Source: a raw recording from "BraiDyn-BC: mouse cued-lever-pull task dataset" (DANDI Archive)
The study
25 mice were imaged across the dorsal cortex over 15 sessions of learning to pull a lever for water after a tone. The same mice were also imaged at rest and, after training, under anaesthesia during sensory stimulation. The collection was made to relate cortex-wide activity to movement and behavioural change.

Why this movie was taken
It is one of the anaesthetised sensory sessions, an unselected excerpt that may be uneventful. Head-fixed female VGluT1-Cre::Ai162 mouse, 178 days old; GCaMP6s in excitatory neurons, wide-field through the intact skull, so population activity, not single cells. Olfactory bulbs top, visual cortex bottom, left hemisphere left (picture may be rotated or mirrored). Left panel: blue-excited fluorescence, fixed contrast. Right panel: blue minus violet dF/F against each pixel's 25th percentile in this clip, -3.0% (black) to +17.8% (white); brighter = more active; some blood-flow signal may remain on vessels. 199 frames, 0 to 59.4 s, about 0.3 s apart, each averaging 9 raw frames, so fast events are blurred. No scale. Stimuli: white noise 3.8-4.8 and 31.6-32.6 s; right whisker pad 12.2-13.2 and 41.9-42.9 s; flashing light to left eye 22.8-23.8 and 51.7-52.7 s. No behavioural video.

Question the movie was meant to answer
Does cortical activity change around each stimulus, where and in which hemisphere, and what does it do between stimuli?

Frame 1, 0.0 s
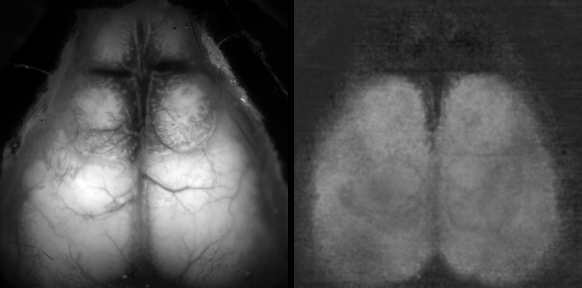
Excitatory (VGluT1) neurons across both hemispheres of the dorsal cortex carry GCaMP6s here, which brightens when spiking and synaptic input raise their calcium. Because the skull is intact, each spot pools many cells and much of their dendrite and axon mesh, mostly in the upper layers. Frontal and motor cortex lie behind the olfactory bulbs, somatosensory cortex at mid-level and to the side, retrosplenial cortex along the midline, and visual cortex at the back.

Sensory pathways largely cross, so the right whisker pad should drive left barrel cortex and the left-eye flash right visual cortex. Noise should engage auditory cortex on both sides, at the lateral edge of this view. Anaesthesia usually leaves these thalamocortical routes working, but sets cortex alternating between synchronised active and silent periods that can mask or mimic responses.

No stimulus is on, so the current activity is probably spontaneous, although the clip starts partway through a session and earlier stimuli are not shown. Both hemispheres sit moderately above their quiet level, broadly and nearly symmetrically, with frontal and lateral cortex slightly higher and a weaker zone in left mid-lateral, probably somatosensory, cortex. That breadth suggests a shared network state, perhaps part of a slow wave, though one frame cannot show whether it is rising or falling. The midline sinus stays low, as expected of a blood vessel.

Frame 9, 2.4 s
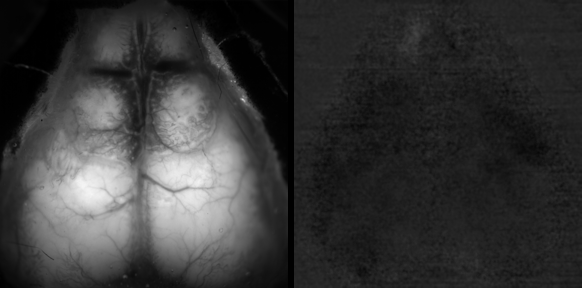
The cortex completes a spontaneous slow-wave active state and falls into a shared silent state, with no stimulus recorded so far in the clip. At 0.0 s the wave was still building. By 0.3 s excitatory populations in the medial and posterior cortex, including visual and retrosplenial areas, brighten to match or exceed the frontal and lateral areas that led. Activity then fades in much the same order: anterolateral cortex drops first, most clearly on the right by 0.9 to 1.2 s, while midline and posterior cortex hold on to about 1.5 s. By 2.1 to 2.4 s both hemispheres sit at or slightly below baseline.

This sequence fits a front-to-back travelling wave, the direction most often reported for spontaneous slow waves in sedated mouse cortex (PMC9722264), probably ended by adaptation currents and loss of recurrent excitation. GCaMP6s decays slowly, so spiking likely stopped before the signal did. The olfactory bulbs brighten weakly around 0.9 to 1.2 s, the left lingering; this could be bulb activity or residual blood-flow signal.

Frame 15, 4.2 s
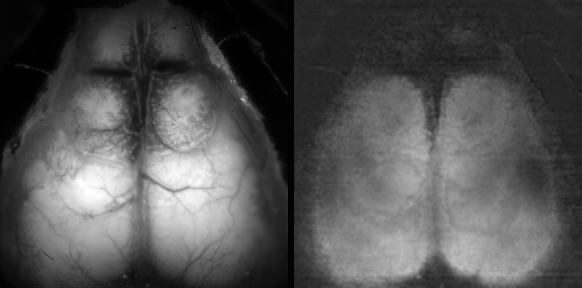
The cortex leaves its silent state in two steps. Surrounding cortex sinks below baseline by 3.0 s, yet a compact population in left medial parietal or hindlimb/trunk somatosensory cortex activates alone. It appears at 2.7 s, peaks near 3.0 s at only about 1.5% and then weakens, without a mirror-image partner. This is spontaneous, probably a local active state that failed to recruit its neighbours.

Then both hemispheres ignite together: frontolateral cortex on both sides and posteromedial visual cortex, the left first, begin to rise at 3.3 s and are clearly active at 3.6 s. Activity fills most of the cortex by 3.9 to 4.2 s. Lateral somatosensory cortex joins last, especially on the right. Two starting zones do not repeat the earlier front-to-back sequence; long-range, callosal or thalamic connections could synchronise them.

Noise begins at 3.8 s, about half a second after these populations started to fire, so the wave was already under way and noise did not trigger it. Noise could still have boosted it, but no early response confined to lateral auditory cortex supports that.

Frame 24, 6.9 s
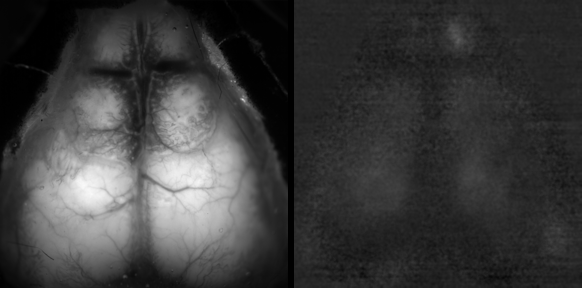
The whole-cortex active state comes in two bursts, peaks between about 4.8 and 5.4 s, then collapses into another shared silent state. Frontolateral cortex, an early starter, pauses at 4.5 s and then fires again together with lateral somatosensory cortex, roughly doubling its signal from 4.8 to 5.4 s. Right lateral somatosensory cortex, the last to join, is recruited by 5.1 s. Retrosplenial and medial visual cortex, which ignited early, are already fading then, while frontal/motor and medial somatosensory populations stay strongly active to 5.4 s. All areas then fall together, leaving only weak, paired medial somatosensory signals at 6.6 to 6.9 s. The first wave ended from the front; this one ends from the back, so shutdown has no fixed route. Early-recruited posterior circuits may simply have fatigued first.

The second burst starts about 1 s into the noise, and posterolateral cortex outlasts medial visual cortex on both sides. Either could include a noise response, but the wave hides any separate auditory component.

The right olfactory bulb rises by about 4% alongside the second burst and keeps 2 to 3% of signal while the cortex quiets, through bulb activity or blood flow. By 6.9 s the left posterior visual rim is just starting to rise again.

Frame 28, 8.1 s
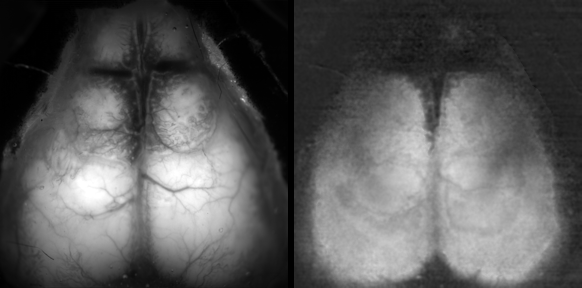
The cortex ignites a third slow-wave active state, this time from the back. At 7.2 s most excitatory populations are silent, but the posterior rim of left visual cortex, reaching toward the midline, is already active, with a much weaker right partner. A faint right posterolateral patch also persists, a remnant of the previous wave or a weak local state. By 7.5 s both visual cortices are active and activity extends forward along the midline. It strengthens through medial somatosensory and frontal cortex by 7.8 s, and fills nearly the whole cortex by 8.1 s. Right anterolateral somatosensory cortex again joins last, suggesting it is less excitable or harder to reach. Recurrent excitation probably carries the front forward, with callosal or thalamic links recruiting the other hemisphere.

The noise ended over 2 s before this onset, so the wave is probably spontaneous, and it shows that visual cortex can start a cortex-wide wave with no flash. The right olfactory bulb stays weakly raised, near 2%, whether the cortex is silent or active, so it does not follow this wave.

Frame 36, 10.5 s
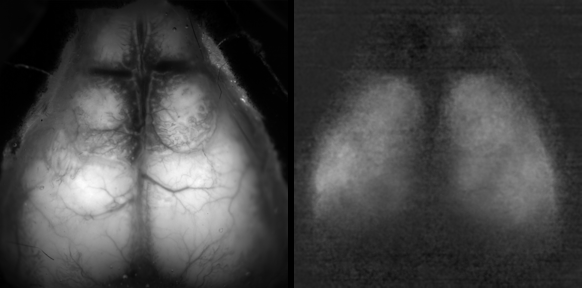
The third active state crosses the cortex from back to front, and each region falls silent roughly in the order it was recruited. Visual and retrosplenial populations, active first, are still strong at 8.4 s but clearly fading by 9.0 s. Medial somatosensory cortex, probably the limb area, then peaks at 9.0 to 9.3 s, more strongly on the right, while frontolateral and left lateral somatosensory cortex stay strong to 9.6 s. By 10.5 s posterior and midline cortex are near baseline, with activity lingering frontolaterally. Each site probably switches off through its own accumulated adaptation, though slow GCaMP6s decay stretches the tail.

Right anterolateral somatosensory cortex joins late but also lasts late, so its delay may reflect its place along the wave's path rather than low excitability.

The left lateral focus, in or near barrel cortex, holds about 15 to 16% from 8.7 to 9.6 s, when it is the most active part of the cortex and well before the whisker stimulus. Activity there alone will therefore not prove a whisker response.

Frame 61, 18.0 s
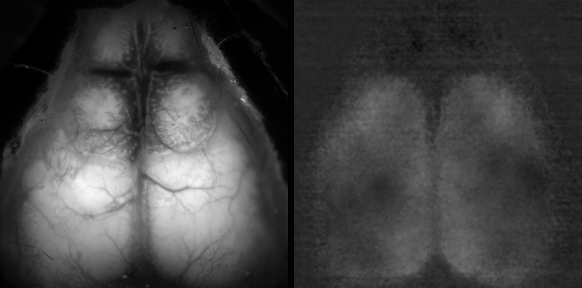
The cortex rests briefly, then fires a whole-cortex active state that starts with right whisker stimulation. At 11.7 to 12.3 s most areas are at or below baseline, with a faint left lateral remnant. Within about 0.4 s of the 12.2 s onset excitatory populations switch on everywhere, and left lateral cortex, in or near barrel cortex, leads: at 12.6 s it is near 5% against 3% on the right and almost nothing in lateral visual cortex. That timing and side fit a crossed whisker response that ignites a wave. The same focus stood out before the stimulus, so one trial still leaves chance possible.

Activity peaks at 13.2 to 13.5 s, and lateral and posterior cortex outlast frontal cortex at 14.4 s. Both olfactory bulbs, the right more, rise with the wave and peak slightly later. Weak paired lateral foci remain at 15.6 s, then everything is silent at 16.8 s, probably through adaptation.

Without a stimulus, frontolateral cortex on both sides then starts to fire alone at 17.1 to 17.4 s. Midline and posteromedial cortex join from 17.7 s, while lateral somatosensory cortex lags, especially on the right. The persistently weak left parietal patch overlies the brightest resting fluorescence, so its low dF/F may be partly optical.

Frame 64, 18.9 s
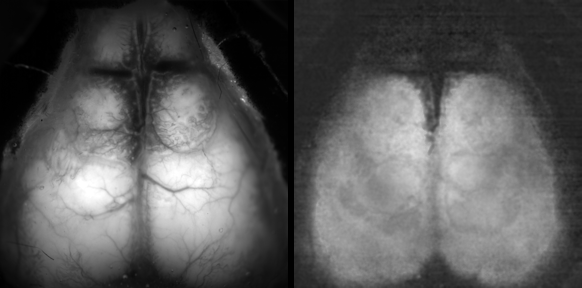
The spontaneous wave that began in frontolateral cortex, and reached posteromedial cortex about half a second later, now recruits both hemispheres into one active state, nearly 6 s after whisker stimulation and 4 s before the flash. The fastest spread occurs up to 18.3 s, when medial and posterior cortex brighten almost together. Such fast, bilateral recruitment suggests that long-range excitatory links, callosal or thalamic, ignite many sites at once after the frontal start, with no smooth travelling front resolved at this frame rate.

Excitatory populations then build more slowly to 18.9 s, probably through sustained firing plus slow GCaMP6s accumulation. Medial frontal/motor cortex and paired medial somatosensory patches, probably limb areas, gain most, while posteromedial cortex on both sides levels off and starts to fade. Lateral somatosensory cortex still lags, especially on the right.

The left parietal patch partly fills in by 18.9 s, so late recruitment contributes to its weakness alongside any optical effect. The olfactory bulbs stay low, again not following the cortical wave.

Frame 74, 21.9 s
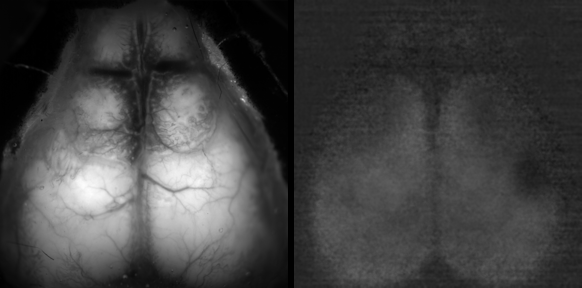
The cortex fires a second active burst before the first has ended, then falls towards silence, all before the flash. By 19.5 s visual and retrosplenial populations have faded to about half their peak while frontal/motor, medial somatosensory and left lateral cortex still strengthen. Left visual cortex reignites first, at 19.8 s, with its right partner about 0.3 s behind. By 20.4 s posterior cortex is strongly active again on both sides, and parts of the medial frontal and paired limb-area somatosensory signals exceed the display ceiling. The medial peak probably sums new firing with calcium and GCaMP6s signal left from the first burst. Frontolateral cortex is already fading, perhaps too fatigued to rejoin, whereas posterior circuits had briefly rested; adaptation there must recover within about a second, or strong drive overcomes it.

Right lateral somatosensory cortex is weak at 20.4 s while its left partner is active, and a compact part remains darkest to 21.9 s. Its early dropout weakens the idea that wave position alone explains its lag; stronger local inhibition or residual blood-flow signal could contribute.

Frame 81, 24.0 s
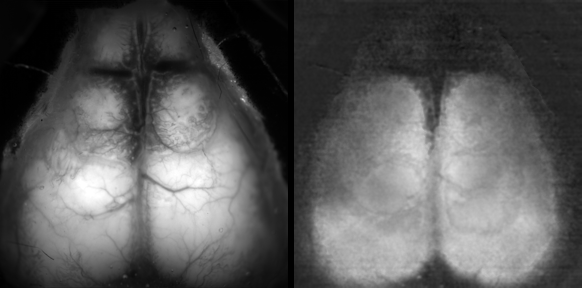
The cortex goes from near-complete silence at 22.5 to 22.8 s into a posterior-led active state that fits a response to the left-eye flash, which began at 22.8 s. Excitatory populations in right visual cortex rise first, at 23.1 s, while left visual cortex has barely moved. By 23.4 s visual cortex is active on both sides, about 7% right against 5% left, with weaker activity forward along the midline, while frontolateral and lateral somatosensory cortex remain silent. Activity spreads forward at 23.7 s and fills most of both hemispheres by 24.0 s, strongest in visual and medial frontal cortex.

Crossed visual input probably ignited a rested right visual cortex, callosal links or scattered light brought in the left about 0.3 s later, and recurrent excitation carried the wave forward. In other sedated mice a light flash likewise starts a slow wave in visual cortex that travels forward (PMC9722264). The earlier posterior starts without a flash were led by the left side, so the right-sided start is better evidence than the posterior position alone, though one trial cannot exclude coincidence.

Left lateral somatosensory cortex now lags at least as much as the right, so the usual right-sided delay is not fixed. The olfactory bulbs stay low.

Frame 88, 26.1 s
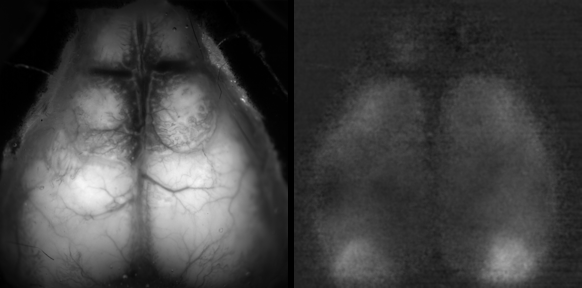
The flash-time active state peaks across most of the cortex between 24.3 and 24.6 s, then shuts down everywhere except in paired, compact patches of visual cortex, probably primary visual cortex. The right patch is not merely slow to fade: after easing at 24.3 s it fires again, reaching its highest level, about 14%, at 25.2 s, roughly 1.4 s after the flash ended. The left patch only pauses in its decay near 25.5 s. Medial frontal and limb somatosensory populations fall together meanwhile, and both patches then weaken to 26.1 s.

Earlier waves usually faded early in visual cortex and left no such pair, so this adds to the right-led onset as evidence for a visual response. Stronger and renewed firing on the right fits crossed left-eye input; scattered light, uncrossed fibres or callosal drive could explain the left. Flashes in awake mice can also evoke a second, slow depolarisation of V1 neurons, peaking 0.4 to 2.0 s after the flash (PMC4537103). A similar rebound or a light-off response could act here, with GCaMP6s decay lengthening the tail. One trial still leaves a chance local state possible.

By 26.1 s frontolateral cortex brightens faintly on both sides, perhaps the start of another wave.

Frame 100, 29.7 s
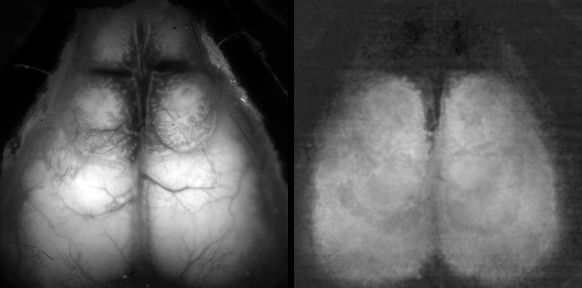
The cortex falls into one of its deepest shared silences, then ignites another posterior-led active state with no stimulus. The paired visual patches fade slowly, leaving only faint traces at 27.3 s, about 3.5 s after the flash ended. Narrow frontolateral strips on both sides remain active at 26.7 s but are nearly gone by 27.3 s, so the activity I suggested might begin a wave stayed local and failed to spread.

At 28.5 s, while frontal and parietal cortex are still silent, left visual cortex reactivates toward the midline, with only a weak right partner. By 29.1 s excitatory populations fire across both hemispheres, strongest at the back, and by 29.7 s frontal and lateral somatosensory cortex and the late-joining parietal patches have caught up. Recurrent excitation probably spread this from the left posterior site, which also led the unprompted posterior starts near 7 and 20 s and may simply be an excitable one.

This unprompted posterior start weakens mere posterior onset as evidence for a flash response. It does not imitate the flash-time wave, though, which began on the right and in more lateral visual cortex; the side of onset and the late compact pair remain the better signs.

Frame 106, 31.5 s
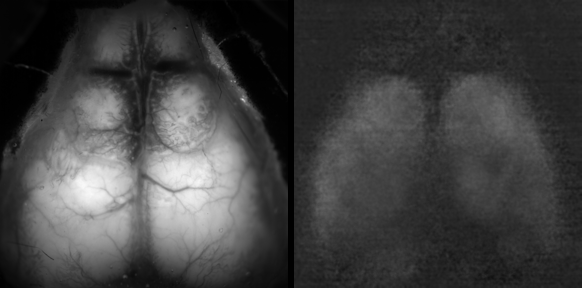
The posterior-led wave sweeps forward and burns out, leaving the cortex nearly silent just before the second noise. Visual and retrosplenial populations, recruited first, are already fading at 30.0 s while frontal/motor cortex gains again to a peak near 30.3 s. Activity then drops almost everywhere between 30.6 and 31.2 s. This repeats the third wave's back-to-front shutdown, as expected if each site fatigues on its own clock.

Right medial somatosensory cortex, probably limb area, outlasts its left partner, while a compact spot just lateral to it again drops out early. By 31.5 s only weak frontolateral and lateral strips and that right medial remnant persist, probably mostly residual GCaMP6s signal.

Left visual cortex, where this wave began, halts its decay at 30.3 s and rises slightly to about 6% at 30.6 s, with no right partner, so it probably fires briefly again. Local visual refiring can therefore follow an unprompted wave, which slightly weakens my flash evidence, although the flash-time patches were brighter, bilateral and strongest on the right.

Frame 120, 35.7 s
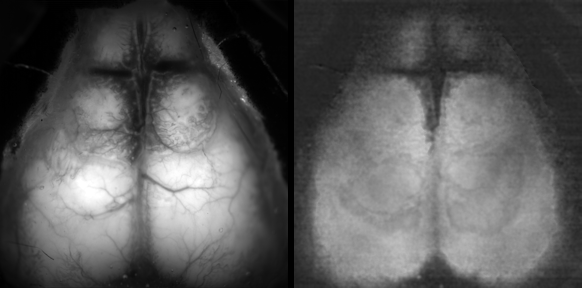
The cortex sinks into a deep, shared silence through the second noise and mostly stays there until 34.5 s, almost 2 s after the noise ended. At 32.1 s, during the noise, the lateral edges show only weak, fading activity left from the previous wave, and no auditory focus appears. Noise therefore does not reliably trigger a wave here. Auditory cortex may simply lie too far lateral to show a local response.

The silence is not complete. The left parietal patch flickers at 33.0 s, and a right frontal and a right lateral spot rise together by about 1% at 33.3 s. These look like small local active states that failed to recruit their neighbours; linked motor and somatosensory cortex is a possible reason for the pairing.

A new active state emerges faintly at 34.8 s and clearly by 35.1 s, too late for a direct sound response. Medial frontal and posteromedial cortex lead on both sides, while frontolateral cortex lags. By 35.7 s nearly the whole cortex is active; long rest probably relieved adaptation and made recruitment broad.

Both olfactory bulbs, weakly raised from 33.0 s, reach about 3% by 35.1 s, similar to the leading cortex, and keep rising as it ignites. Bulb and cortex can therefore rise together, though blood flow remains possible.

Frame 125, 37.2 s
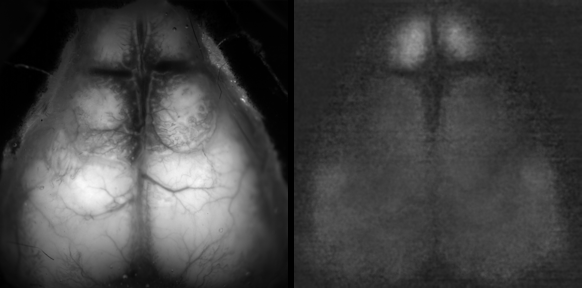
The cortex ends this active state quickly, while both olfactory bulbs become more active. Excitatory populations across both hemispheres peak at 36.0 s, with medial frontal and limb somatosensory cortex still gaining, then fall almost together to near baseline by 37.2 s. Retrosplenial cortex dims slightly ahead, by 36.3 to 36.6 s. The peak is brief compared with the earlier double burst, so adaptation or inhibition probably stopped it before recurrent firing could rebuild. Paired far-lateral patches, in lateral somatosensory or neighbouring auditory cortex, outlast the rest; with no stimulus on, they are probably the wave's late-fading edge.

The bulbs brighten steadily through this collapse and are the most active region at 37.2 s, the left slightly more. Their rise cannot be slow GCaMP6s decay, and its size, comparable to a cortical wave, makes residual blood flow a weaker explanation. Mitral and tufted cells, which use VGluT1, probably contribute, perhaps driven by nasal airflow or local bulb circuits. Bulb and cortex can thus overlap without sharing one clock.

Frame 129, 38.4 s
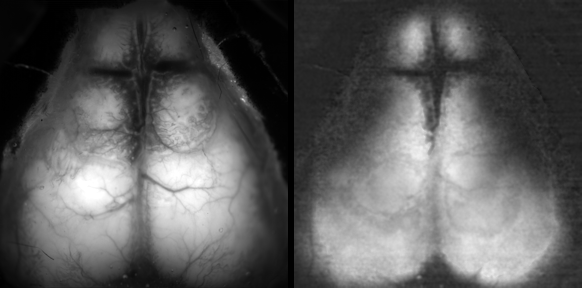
The cortex starts a new active state before the last one has fully decayed, and this one recruits just the medial and posterior regions. At 37.5 s, with the cortex still about 2% above baseline, excitatory populations in medial visual and retrosplenial cortex of both hemispheres begin to rise together. By 37.8 s activity has run forward along the midline into medial frontal cortex, and both zones strengthen together to 38.4 s, with medial somatosensory cortex, probably limb areas, filling in between. No stimulus has been on for 5 s and the whisker stimulus is still over 3 s away, so this is spontaneous.

Frontolateral cortex and the neighbouring anterior somatosensory cortex stay near baseline on both sides, although they often led earlier waves. The same frontolateral region dropped out of the second burst near 20 s, so it probably recovers more slowly from adaptation, though local inhibition could also hold it down.

The olfactory bulbs stay active throughout and keep rising, the left still stronger, while the cortex passes from its dip to strong firing. This supports sustained bulb activity with its own timing.

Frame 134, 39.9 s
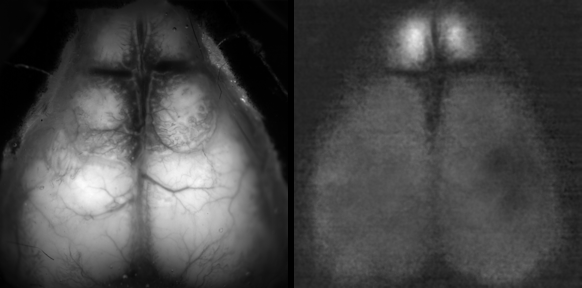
The medial and posterior active state reaches its peak and shuts down without recruiting frontolateral or anterior lateral somatosensory cortex, which then fires on its own. Excitatory populations in medial frontal, limb somatosensory and visual cortex are strongest at 38.4 to 38.7 s, then fade almost together from 39.0 to 39.6 s, so no clear shutdown wave runs through them. The border with silent frontolateral cortex barely moves even at peak drive, which suggests that adaptation or local inhibition there blocked the spread.

From 39.6 s frontolateral cortex rises on both sides, from about 0 to 4% at 39.9 s, while everything medial to it is still falling. This is as quick as other onsets and opposite in direction to its neighbours, so it is probably new local firing once the block lifted. By 39.9 s the two levels have met and the cortex looks even, at 3 to 4%. The compact right lateral somatosensory spot stays lowest, as in earlier shutdowns.

Both olfactory bulbs remain strongly active, the left more so, while cortex dims around them. Bulb activity has now outlasted two cortical active states, so it does not depend on ongoing activity in this dorsal cortex. The whisker stimulus is still 2 s away.

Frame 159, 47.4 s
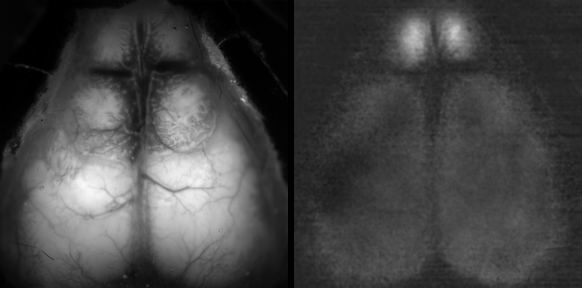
The cortex passes from a frontolateral flicker and a deep silence into a full active state during right whisker stimulation, then into a spontaneous one. The frontolateral firing peaks at 40.2 s, stays local and is gone by 41.1 s. The next wave starts at 42.0 s, within 0.4 s of whisker onset, but in left posteromedial visual cortex and along the midline, where unprompted waves have also begun. By 42.9 s it fills both hemispheres at up to 10 to 12%, and left lateral cortex, in or near barrel cortex, is favoured, about 11% against 7% on the right. At 43.8 s that left focus still outlasts its partner. Onset locked to both whisker stimuli and a left lateral bias each time suggest a crossed response added to a wave, although this site has also stood out spontaneously.

At 45.0 s a right frontal and a right lateral somatosensory site fire together unprompted, and from them a wave fills both hemispheres by 46.2 s. Left lateral somatosensory cortex is now the weakest region and remains lowest at 47.4 s, as expected of a right-led wave meeting a recently active left side; residual blood flow may contribute.

Both olfactory bulbs stay active throughout, peaking near 43.5 s and then declining slowly, further supporting their independence from these cortical waves.

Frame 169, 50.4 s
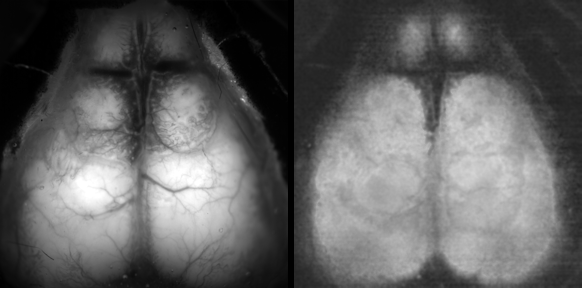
The cortex drops into a deep, shared silence and then ignites an unprompted active state that travels from front to back. By 48.0 to 48.3 s the previous wave is gone, with left lateral somatosensory cortex sinking first and medial visual and retrosplenial cortex last. Frontolateral and right lateral populations begin to rise at 49.2 s and fire clearly by 49.5 s, further back on the right, while visual cortex is the darkest region. Activity then reaches medial and parietal cortex by 49.8 s, the posterior visual rim still lagging, and fills both hemispheres by 50.4 s. Recurrent excitation probably carries the front. Shutdown order predicts this start poorly: the left lateral cortex that quieted first is not the first to reignite, so frontolateral excitability or thalamic drive probably matters as much as local recovery.

Left lateral somatosensory cortex, weakest in the last wave, now joins strongly, so that deficit was transient. The left parietal patch again lags.

Both olfactory bulbs keep dimming slowly, from about 11% to 8 or 9%, as the cortex goes silent and reignites, keeping their own timing. Visual cortex is already active about 1.3 s before the flash, which may mask or weaken its response.

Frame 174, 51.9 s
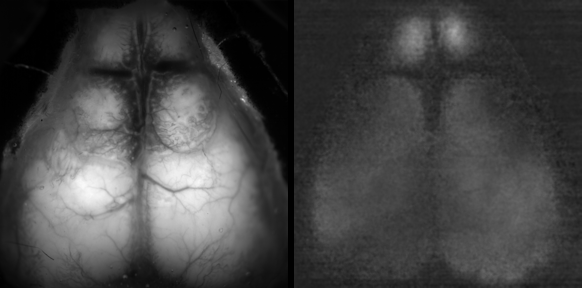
The cortex's active state peaks at 50.7 s and has largely collapsed when the left-eye flash begins at 51.7 s, with most areas still 1 to 4% above baseline at 51.9 s. Posteromedial visual and retrosplenial populations, among the last recruited, fade early, alongside frontolateral cortex, where the wave began. Paired posterolateral areas and right medial somatosensory cortex, probably limb area, hold on longer. Shutdown order therefore does not follow recruitment order here, which weakens a simple picture of each site running down on its own clock; differences in local inhibition or recurrent drive probably matter too.

At 51.9 s right posterior visual cortex stops decaying, holding near 3.7%, while its left partner and the rest of the cortex keep falling. This starts 0.2 to 0.5 s after flash onset, about the delay at which right visual cortex answered the first flash, so it is probably the first sign of a crossed response, though still too weak to be sure. That flash met a rested cortex, whereas this one meets neurons only 1 s past a wave's peak and perhaps still adapted.

Both olfactory bulbs hold at about 7 to 9% as cortex falls, neither following the wave nor rebounding.

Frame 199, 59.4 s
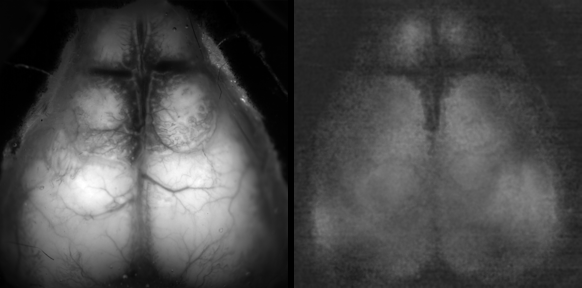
The cortex answers the second left-eye flash much as it did the first, making a genuine visual response likely. At 52.2 s right visual cortex leads, near 7% against 3 to 4% on the left, and the left catches up by 52.5 s. By 53.1 s both hemispheres are active, most strongly in visual cortex and little in lateral cortex. As that wave fades, compact, paired populations, probably in primary visual cortex, dip and fire a second time: the right reaches 12% at 54.3 s, the left 11% at 54.6 s, nearly 2 s after the flash ended. They are still faintly visible at 55.8 s in an otherwise silent cortex, and are gone by 57.0 s. Rebound or light-off firing in a crossed pathway, then callosal recruitment, could explain this. The cortex's recent activity did not prevent a strong response.

An unprompted wave starts at 57.0 s in right frontal and right lateral cortex, becomes bilateral frontally by 57.3 s and sweeps back to fill both hemispheres by 58.2 s, yet the same visual sites are relatively weak, suggesting local fatigue or residual blood flow. As it fades by 59.4 s, paired posterolateral areas outlast the rest, the right more broadly, although no noise is on. Both olfactory bulbs decline from 54.3 s to 58.2 s while cortex goes silent and then reignites, keeping their separate timing.

